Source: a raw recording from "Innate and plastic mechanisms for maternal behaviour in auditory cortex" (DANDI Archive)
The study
Mouse pups away from the nest emit ultrasonic distress calls, and virgin females can learn to retrieve them while co-housed with a mother and litter. The authors imaged calcium in excitatory or inhibitory neurons of female auditory cortex during pure tones, pup calls and tempo-morphed calls, asking how much of the sensitivity to calls is innate and how experience and oxytocin shape it.

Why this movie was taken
It is one of many recordings, unselected for what it shows. Mouse NV103 (C57BL/6) is a pup-naive virgin never co-housed with pups, a control for hearing calls under the microscope on three consecutive days; this is day 1, with pure tones. In vivo two-photon imaging of excitatory neurons; the indicator is not named, and a cell brightens as calcium rises with firing. One grey panel, 3.9 frames/s, clip time 0-58.11 s, from raw frames 105-338 of 1450. Tone times and scale are not recorded. Each frame is a 7-frame (1.8 s) running mean, smoothed by 1.3 px, so fast events are blurred; flickering grain is photon noise. Contrast is fixed; motion and bleaching are uncorrected; the view may be rotated or mirrored.

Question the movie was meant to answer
Do excitatory neurons in this field change in brightness while tones are played, and if so which ones and when?

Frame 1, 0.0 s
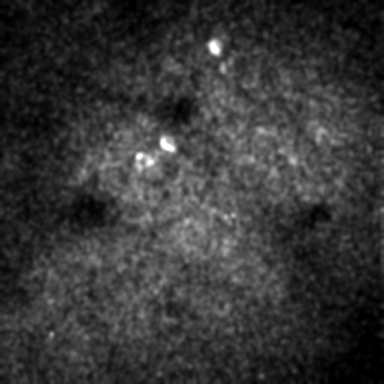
Excitatory neurons of a virgin female's auditory cortex sit here in a dense mesh of dendrites and axons. Sound-driven input reaches them through the thalamus and from neighbouring cortical cells, while local inhibitory neurons restrain them. When one fires, voltage-gated channels admit calcium, the indicator binds it and the cell brightens within a fraction of a second, then fades more slowly as calcium is pumped out. In other auditory cortex recordings, responses to tones are sparse and variable, and neighbours often prefer different frequencies. This mouse has never lived with pups, so the tones probe its tuning before any such experience.

At this moment most of the population looks quiet: the neuropil glows weakly, and a few faint rings with darker centres are probably resting cell bodies whose indicator is kept out of the nucleus. Dark gaps in the mesh are probably blood vessels, which carry no indicator. Two compact bodies and a neighbouring cluster of bright spots stand far above the rest. They could be neurons firing now, but their small, solid or granular form also fits indicator-overfilled, unhealthy cells or autofluorescent deposits. Only a rise and decay in brightness would show firing, and one frame cannot supply that.

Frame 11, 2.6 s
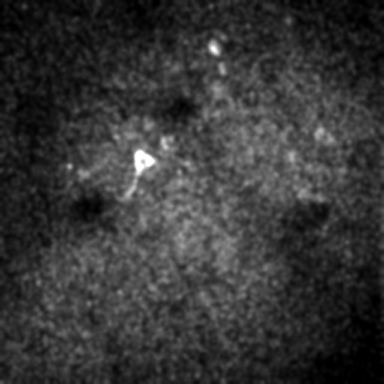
One excitatory neuron fires strongly here, probably in a burst. Between 2.0 and 2.6 s the granular cluster flares into a single triangular cell body around a small dark nucleus, and a process leading away from it lights up too. Calcium has probably entered the soma and a dendrite together, as spikes travelling back into dendrites open voltage-gated channels there. The surrounding tissue keeps its layout during the jump, so a focus shift is unlikely. Because each frame averages those around it, the display can show the rise up to 0.8 s before the cell fires. This corrects the earlier note: the cluster is one living, responsive neuron, not a deposit or an overfilled cell.

The compact body beside it fades over the first two seconds to a faint ring, and the distant bright body also loses nearly a third of its excess over the tissue around it. Calcium being cleared from two cells after earlier firing would do this, although a vessel gap and some fine spots also change then, so slight tissue movement may contribute. No other cell clearly flares. Whether a tone drove this sparse event cannot be told without tone times.

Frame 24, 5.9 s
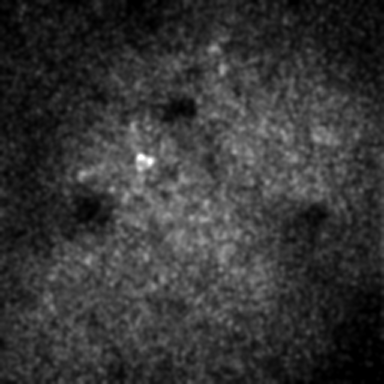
The burst is ending, and the excitatory neuron is probably pumping calcium back out across its membrane and into internal stores. Its soma stays bright to about 4.1 s, with the nuclear gap filling in, then drops sharply by 4.9 s. The process dims by 4.1 s and is almost lost by 4.9 s; a thin neurite, with much membrane per volume, clears calcium quickly, though its weaker signal would also vanish first. The running mean stretches brief events, so firing may have been shorter than this plateau.

The soma returns to its earlier granular form. The previous note went too far in ruling out deposits: this living neuron may contain persistently bright granules.

The distant bright body and the faint neighbouring ring also fade. Calcium could be falling in both, but the vessel gaps sharpen as well, so slight focus drift may contribute. No new cell clearly fires.

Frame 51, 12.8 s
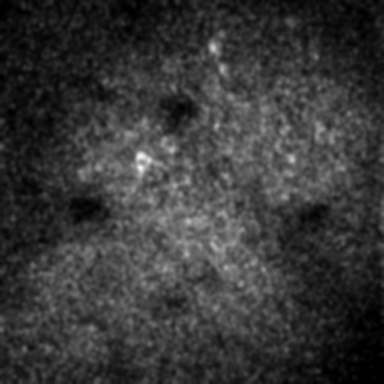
The excitatory neuron that fired earlier has settled to a low calcium level and does not burst again in these seven seconds. Its soma stays a bright ring around a dark nucleus, with no second flare, as expected when the indicator sits in the cytoplasm of a resting cell. The bright spots lie at the corners of this triangular ring, and one has dimmed by 12.8 s, so they are more likely cytoplasm where dendrites leave the soma than the persistent granules I suggested.

A process below the soma becomes traceable at about 9.2-10.5 s, then weakens. Synaptic input could raise calcium there without a somatic burst, but slight focus drift could equally bring the dendrite into the plane.

The distant body and the neighbouring neuron brighten modestly together from about 7 s, peak near 9.2 s and are dim again by 10.8 s. A small shared calcium rise is possible, but a plane shift could also touch both, and the dendrite appears in the same seconds. No other cell shows a clear transient, so any tones played here left no response that stands out from drift and noise.

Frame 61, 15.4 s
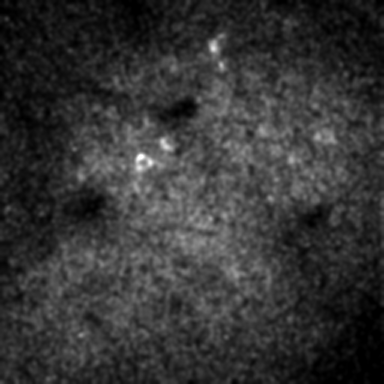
A brief calcium rise spreads through the neuropil, the mesh of dendrites and axons between the cell bodies. The central and lower mesh brightens by about 10% from 12.8 s, peaks near 13.8 s and is back to rest by 15.1 s; without the running mean it probably lasted about a second. The mesh around the burster and on the far side changes much less, so a flicker of the laser is unlikely. In visual cortex, such neuropil signals report the combined activity of many axons and dendrites (PMC5519560), so a volley of input may have reached this patch. A tone, spontaneous activity or a small movement of the animal could have set it off.

The neuron beside the burster brightens with it, from a faint ring at 12.8 s to a vivid crescent around a dark nucleus at about 14.3 s, and is fading at 15.4 s. The distant body rises and falls over the same seconds. Calcium in these cells is a reasonable reading, though the nearby vessel gap turns oblique and a thin dark line, probably a capillary, appears, so slight drift may contribute. A slender process in the central neuropil, probably a dendrite, stands out from 13.1 to 14.3 s and is lost by 14.8 s, so it probably shares the rise.

The earlier burster keeps its ring and does not flare.

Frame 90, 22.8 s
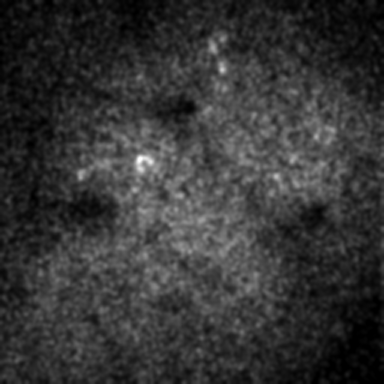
The excitatory population stays mostly quiet, and the earlier burster does not fire. It keeps a bright cytoplasmic ring around its dark nucleus throughout, so its calcium probably stays near resting level. The ring opens on one side by 22.8 s, as expected if the focal plane cuts the soma at a slightly different depth.

The neighbouring neuron drops from a vivid crescent to a faint outline between 15.4 and 16.6 s, returns weakly as a ring at 18.9 s, and is nearly lost from 20.2 s. The first drop continues the fade that began near 14.3 s and takes about two seconds, which suits calcium clearance. The thin capillary-like line fades and the vessel gap beside the cell keeps changing shape, so movement remains a rival.

The distant body dims to 17.4 s, then about doubles its brightness by 18.9 s as one compact body, with the bead on the process below it brightening too. It stays raised to about 21.5 s before falling to a chain of spots by 22.8 s. A quick rise and slower fall in body and process together is what a calcium transient would give, but the small size of the cell makes it sensitive to depth. No tone response can be assigned.

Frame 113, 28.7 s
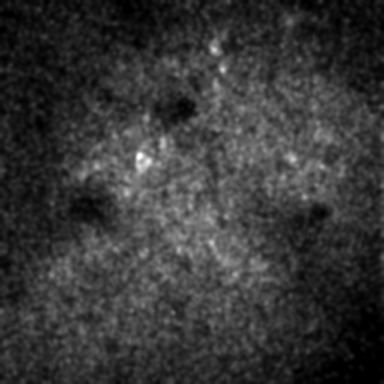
The excitatory population stays quiet, and no cell shows a somatic burst. The earlier burster changes shape more than brightness: its open ring closes into a small triangle by 25.6 s, and its nuclear gap has narrowed by 28.7 s. A large calcium rise should brighten the whole soma and its processes, as at 2.6 s, so the plane is probably cutting this cell at another depth.

Short, thin processes on the far side, probably dendrite segments, sharpen at 24.8-25.6 s and are mostly lost by 27.6 s. Local calcium entry is possible, but the nearby vessel gap blurs and then darkens over the same seconds, favouring tissue movement. A small body beside the burster appears at 24.8 s, weakens at 26.6 s and returns, which is equally ambiguous.

The distant body stays dim but compact, and thin processes leave it on opposite sides, one carrying the bead below. It is therefore probably a small cell body, or the edge of one, with its dendrites in the plane. Without tone times, none of this can be called a sound response.

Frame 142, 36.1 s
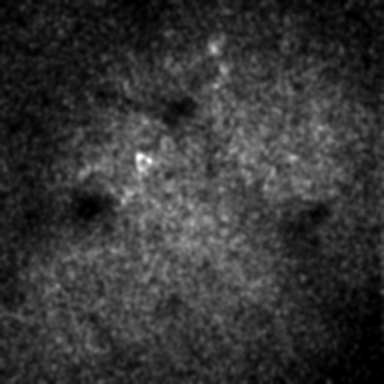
The excitatory population remains quiet over these seven seconds, with no somatic burst. The earlier burster keeps its cytoplasm bright around a dark nucleus: the ring is clear at 30.0-31.2 s, opens on one side at 32.3-33.5 s and closes into a triangle by 34.8 s. Its process never lights up as it did at 2.6 s, so calcium probably stays near rest while small tissue movements change the slice through the soma.

The small body beside it becomes a crescent at 31.2 s, is brightest as a small oval at about 34 s and is a faint outline at 36.1 s. It is probably the neighbouring neuron described earlier, not a separate body. The distant body also brightens modestly, to about 33.5 s, and falls back by 34.8 s. A modest calcium rise in both is possible, but the adjacent vessel gap also changes shape, so movement remains a rival explanation.

A far-side spot fades and returns weakly. No tone response is identifiable.

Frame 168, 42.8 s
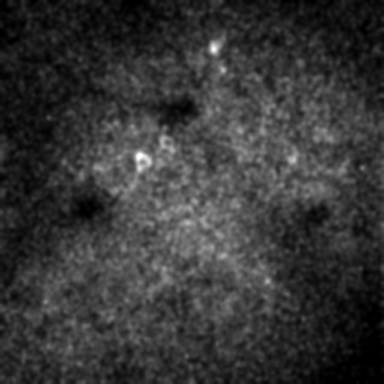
The earlier burster may admit a little calcium here, but it does not burst again. Its soma is dimmest at 39.4 s, then brightens modestly by 40.4 s, when a process leading away from its base, probably a dendrite, becomes traceable. The process is still visible at 41.7 s and fainter at 42.8 s. A few spikes or synaptic input could raise calcium in soma and dendrite together. However, the nucleus stays dark and the gain is far below the flare at 2.6 s, so the dendrite could simply have moved into the focal plane, as suspected at 9.2-10.5 s.

The neighbouring neuron goes from a faint outline to a small patch at 38.4-39.4 s, weakens, and becomes a thin ring around a dark nucleus by 41.7-42.8 s. The distant body follows nearly the same course: brighter at 39.4 s, dimmer than the bead on its process at about 41.5 s, and bright again by 42.8 s. The two cells could share input, but the vessel gap beside the neighbour also lengthens and shortens, so changing depth remains possible. The rest of the population shows no clear transient, and no tone response can be assigned.

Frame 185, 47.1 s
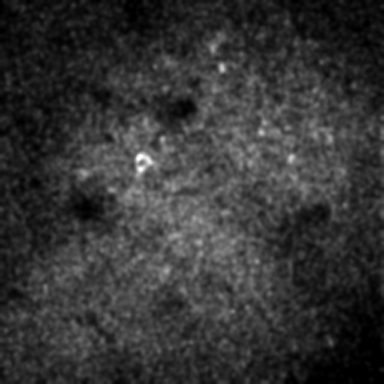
The excitatory population stays quiet, with no somatic burst. The earlier burster keeps a bright cytoplasmic ring: it rounds out at 44.3-45.6 s, its nuclear gap looks paler at 45.6-46.3 s, and it is triangular around a dark nucleus again by 47.1 s. Its dendrite is largely lost by 43.5 s while the soma stays bright. Fast clearance from a thin branch could do that, but so could the branch leaving the focal plane, so the modest calcium entry I suggested at 40.4 s remains unproven.

The distant cell gives some evidence of movement. Its body dims from 44.3 s as the bead on its process becomes the brighter part, which tissue sliding past the focal plane would produce; opposite calcium changes in one small cell are less likely. The neighbouring neuron's ring fades by 45.1 s and returns only as a faint fragment, while vessel gaps on both sides change shape, so its dimming is not clearly calcium clearance. No tone response can be assigned.

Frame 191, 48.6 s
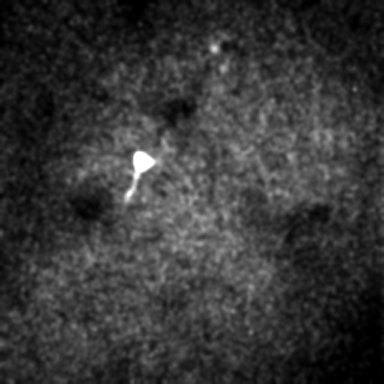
The earlier burster fires again, much more strongly than anything since 2.6 s. Its ring holds a dark nucleus until 48.1 s, then by 48.4 s the soma brightens slightly and a dendrite from its base becomes faintly traceable. By 48.6 s the soma is a solid bright triangle and the dendrite is vivid, already brighter than at any point in the first burst. Spikes have probably opened calcium channels in the soma and, by travelling back, in the dendrite. The faint dendrite at 48.4 s does not prove that it led, because the running mean blurs onset and shows it up to 0.8 s early.

The tissue may shift a little at the same moment, since the vessel gap beyond the dendrite softens while the others change no more than usual. Movement alone is a poor explanation: through the many shape changes of the past 40 s the soma and dendrite never came near this brightness. The nuclear gap disappears sooner than in the first burst, suggesting a larger rise, although display saturation and light from cytoplasm above and below would also hide it.

No other soma joins in clearly: far-side spots fade, and the distant body begins to regain brightness, too gently to call firing. Sparse firing in one neuron could be tone-driven or spontaneous.

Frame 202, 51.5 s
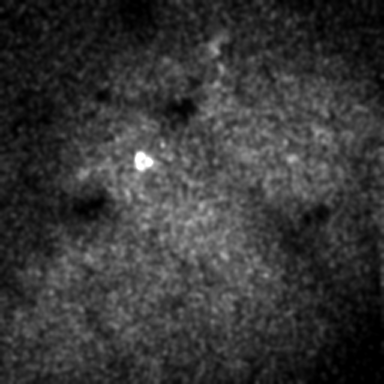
The burst is over, and the excitatory neuron is clearing its calcium, with the dendrite emptying slightly before the soma. The dendrite stays bright to 50.2 s, fades sharply at 50.4 s and is gone by 50.9 s, while the soma looks solid until its nuclear gap reopens, still pale, by 51.5 s. Display saturation exaggerates that delay: the soma's unsaturated edge is fading by 50.4-50.7 s too, only about a quarter second behind the dendrite, much as after the first burst. A thin branch has more membrane and pumps per volume, so it probably recovers faster, although slight drift may contribute as the vessel gaps change.

The dendrite's roughly 1.8 s plateau matches the running-mean window, so the real calcium peak was probably much shorter, one brief burst near 49.2 s. The dendrite peaks at about twice the rise of the first burst.

Faint processes at the soma's opposite corner at 49.2-49.7 s, then a wedge until 50.9 s, suggest calcium also rose in other dendrites, though the wedge could belong to the neighbouring neuron. The distant body brightens modestly to 49.2 s and falls back by 51.2 s, overlapping the burst; it may share input or drift through the plane. A far-side spot appears at 50.2 s and persists, too small to call firing.

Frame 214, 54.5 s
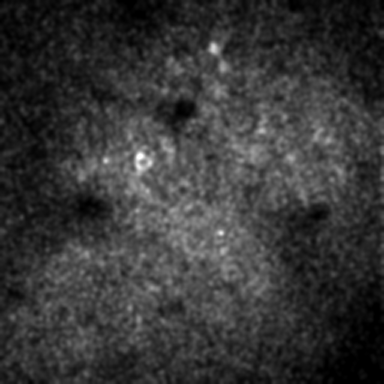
The excitatory neuron finishes recovering from its burst: calcium falls in the soma, and the pale nuclear gap of 51.5 s deepens until a dark nucleus sits inside a bright cytoplasmic ring by about 53.0 s. It stays a ring to 54.5 s, so no second somatic burst follows.

Its dendrite reappears at 52.5 s, is clearest at 53.0-53.5 s and is mostly lost by 54.0 s, while the soma dims. Local synaptic calcium entry could do this, but a branch drifting through the focal plane is at least as likely. This weakens my earlier claim that the dendrite emptied before the soma, since its disappearance may have been partly drift.

A tiny spot in the central neuropil appears at 53.0 s and another beside the burster at 54.0 s; both persist to 54.5 s. They could be spines or boutons admitting calcium, but the running mean would also stretch a single-frame noise flash this way. No other soma clearly fires.

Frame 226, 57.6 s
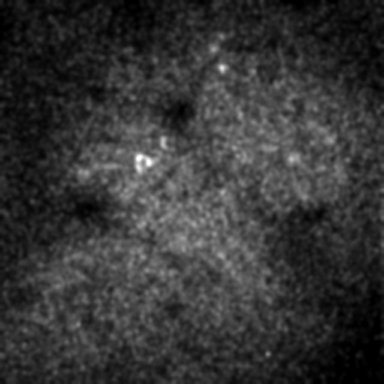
The excitatory neuron stays near rest after its burst, with no further somatic flare. Its cytoplasm remains a bright ring around a dark nucleus, becoming more triangular by 56.1 s. Its basal dendrite is traceable at 56.6 s and largely lost by 57.1 s. Local synaptic calcium entry could do this, but without a matching rise in the soma, a branch crossing the focal plane is at least as likely.

The distant cell supports drift: its body fades while the bead on its process brightens by 57.6 s, as at 44-47 s. The neighbouring neuron re-forms as a small ring at 56.1-56.6 s, then a crescent, so its change is equally ambiguous.

The tiny central spot is gone by 55.0 s, and those beside the burster by about 56.6 s. Each lasts roughly one averaging window, so single-frame noise now seems likelier than the spines or boutons I suggested. No other soma clearly fires, and no tone response can be assigned.

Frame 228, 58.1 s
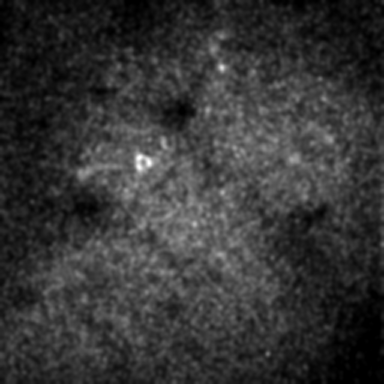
The excitatory population stays quiet over this last half second, with no somatic burst. The earlier burster keeps a bright cytoplasmic ring, now more complete around its dark nucleus, and its basal dendrite stays dark, so its calcium probably remains near rest. The neighbouring neuron's crescent and a far-side spot dim slightly, while a thin curved process on the burster's other side, probably a neurite, becomes a little more continuous. These changes are small enough for noise or slight drift to explain.

Across the clip, only one neuron gives convincing bursts, displayed from about 2.6 s and 48.6 s, each with soma and dendrite brightening together and then recovering. The neuropil gives one brief shared rise near 13.8 s, and the neighbouring neuron and distant body brighten with it; their other changes cannot be separated from movement. Such sparse activity could be a selective tone response or spontaneous; so few events without tone times cannot decide, and weak responses elsewhere could be hidden by noise.

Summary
Excitatory neurons of auditory cortex receive sound-driven input through the thalamus and from cortical neighbours, while inhibition keeps firing sparse. Spikes open calcium channels in the soma and dendrites; the indicator brightens, then fades as calcium is pumped away.

Through most of this minute the visible population stayed quiet. One neuron fired convincingly twice. Its soma and a dendrite brightened together between 2.0 and 2.6 s, and the soma dropped back by 4.9 s. After more than 40 s without a comparable event, both flared again at 48.4-48.6 s, the dendrite about twice as strongly. The dark nucleus was back by about 53 s. The running mean shows onsets up to 0.8 s early, so the cell probably fired near 3.1 and 49.2 s.

Between the bursts, the central and lower neuropil brightened once, by about 10%, peaking near 13.8 s and gone by 15.1 s. A neighbouring neuron and a distant body, probably a small cell body with processes, rose with it. Both had been brightest at 0.0 s and rose and fell irregularly afterwards, partly together. Vessel gaps changed shape throughout, so tissue movement may explain some of this.

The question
The movie answers this partly. One excitatory neuron clearly changes in brightness, in bursts displayed from about 2.6 and 48.6 s. One vessel gap shifted as the second burst began, so movement may have accompanied it. But no other shift in this minute made the cell flare, and in another recording of the same field larger shifts smeared or hid it. The neuropil rise near 13.8 s is a second clear change, spread over many processes and uneven across the field, so not a laser flicker. The neighbouring neuron and distant body probably share it, but their other changes cannot be separated from drift.

Whether tones caused any of this is not answered at all: tone times are missing, and so few events cannot separate a selective response from spontaneous activity. Noise and averaging could hide weak responses elsewhere.

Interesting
1. The bursting neuron stays brighter than most other somata even at rest. It may express more indicator, or have raised calcium from steady low-rate firing. I am confident of the brightness, not the cause; its dark nucleus argues against overfilling. A co-expressed inert marker and cell-attached recording would separate these.

2. The dendrite brightens with the soma in both bursts and recovers about a quarter second before it, then sometimes reappears without a somatic flare (9.2-10.5, 56.6 s). The bursts suggest back-propagating spikes, fairly likely; the solo appearances could be local synaptic calcium but are probably drift. Fast multi-plane imaging with a static marker could decide.

3. The neighbouring neuron and distant body start bright together at 0.0 s, never regain that level, and rise together again near 9.2, 14.3 and 43 s. They may share input, and the neuropil rise at 13.8 s supports that for one of these; a shared focus shift is the rival. Motion-corrected raw frames with tone times would show whether tones drive the shared rises, and a z-stack would confirm what the distant body is.

